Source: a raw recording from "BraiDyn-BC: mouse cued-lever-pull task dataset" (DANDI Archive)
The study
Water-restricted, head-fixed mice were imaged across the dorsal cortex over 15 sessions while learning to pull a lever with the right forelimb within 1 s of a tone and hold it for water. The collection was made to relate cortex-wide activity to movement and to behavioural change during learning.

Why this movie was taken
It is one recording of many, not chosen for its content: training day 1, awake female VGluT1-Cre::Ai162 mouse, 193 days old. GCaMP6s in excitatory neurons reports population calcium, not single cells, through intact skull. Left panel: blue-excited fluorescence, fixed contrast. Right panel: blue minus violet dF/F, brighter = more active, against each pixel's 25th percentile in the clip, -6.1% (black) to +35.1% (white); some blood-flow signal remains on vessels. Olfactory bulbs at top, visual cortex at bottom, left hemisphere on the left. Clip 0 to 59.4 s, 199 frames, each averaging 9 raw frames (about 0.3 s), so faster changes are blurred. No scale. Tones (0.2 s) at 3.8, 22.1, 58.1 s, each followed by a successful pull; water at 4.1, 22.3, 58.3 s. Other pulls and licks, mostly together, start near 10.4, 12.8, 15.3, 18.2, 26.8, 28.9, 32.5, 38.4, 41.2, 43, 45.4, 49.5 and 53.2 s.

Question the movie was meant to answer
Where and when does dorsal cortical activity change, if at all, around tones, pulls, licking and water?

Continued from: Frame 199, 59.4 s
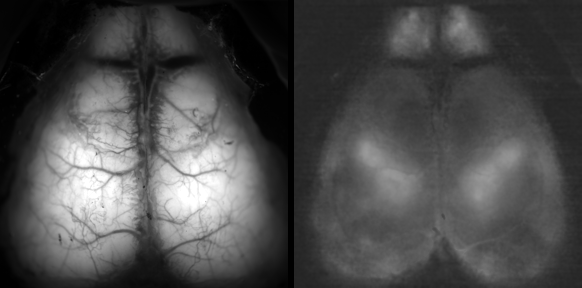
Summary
Excitatory neurons across both hemispheres moved between recurring, largely symmetrical network patterns. In one, medial frontal, motor and retrosplenial cortex were active while limb/trunk somatosensory cortex stayed quieter (1.2, 15.0, 37.5–38.1, 52.5 s). In the other, paired limb/trunk and parietal bands dominated during or after pulls (8.1, 18.9, 27.6, 35.1, 39.0, 54.3, 59.4 s), probably carrying body feedback: over 2 s periods, limb activity rose and fell with the load-sensor movement record (rank correlation about 0.7), while anterolateral frontal activity did not (about 0.2).

Brief synchronous bursts broke into this alternation. Some were frontal–motor with lateral margins (1.5, 26.7, 42.9, 45.3, 48.6, 56.7–57.0 s); others also recruited visual cortex strongly (12.9, 41.1 s). Most ended within about a second, often with cortex falling below baseline, possibly through recruited inhibition; the deepest such trough followed the first burst (2.4–2.7 s). Frontal–motor bursts occurred with and without recorded pulls. Motion and blood absorption accounted for only about 2 points of the largest peaks, but contributed more to the diffuse rises at many pulls.

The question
Partly. Cortical activity changes around most pulls and licks: some onsets are widespread (12.6, 41.1 s), and bilateral limb/trunk and parietal activity often follows (27.6, 39.0, 59.4 s), lasting as long as pulling continues. Because unrewarded, untoned pulls show this too, neither tone nor water is needed.

Rewarded trials bring diffuse rises (4.2–4.5, 22.5, 58.5 s), mixed with a vascular signal. Tone, pull and water fall within about 0.3 s, so their effects cannot be separated. Left motor cortex shows no consistent lead. A left bias appears only in a medial, probably hindlimb/trunk, patch after one reward (23.1–24.3 s), and the strongest asymmetry favours the right, in visual and barrel cortex (45.3 s). Strong activity without recorded pulls or licks (1.5, 48.6, 56.7–57.0 s), only three tones and one session limit conclusions, and learning cannot be assessed.

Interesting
1. The olfactory bulbs fall during the medial pattern and rise with body movement, on average 0.3–0.6 s after limb cortex; three other recordings, one from this mouse, show the same lag. Sniffing that accompanies movement, or slower calcium decay in the bulbs, could explain it. Confidence is high for the association and low for the cause; at two medial states the bulb fall came first (36.6, 47.7 s). Record respiration and pupil, then measure lags across sessions.

2. Stereotyped frontal–motor bursts occur without recorded pulls or licks and with little body movement (1.5, 56.7–57.0 s). They could be small face movements, arousal events or interictal-like discharges, which in some GCaMP6 lines are brief, symmetrical, anterolateral and occur at about 0.1 Hz or more (PMC5604087), close to the rate here. Similar bursts recur in this mouse a week later, mostly at pulls, and are smaller in clips of two other mice. The events are clear but the cause is uncertain. Combine face and body video with local field potentials, and compare with another indicator.

3. The midline sinus and veins brighten at all three rewarded pulls and at several unrewarded ones (10.5, 15.6, 32.7, 38.4, 53.4 s). The inferred violet signal brightens too while the brain hardly moves, so blood absorbs less light, opposite to engorgement. Pressure around the brain squeezing the veins during effort is one guess. I am confident it is not mainly neuronal, but unsure of the mechanism. Examine the violet channel directly, record intracranial pressure and muscle activity, and repeat in GFP mice.

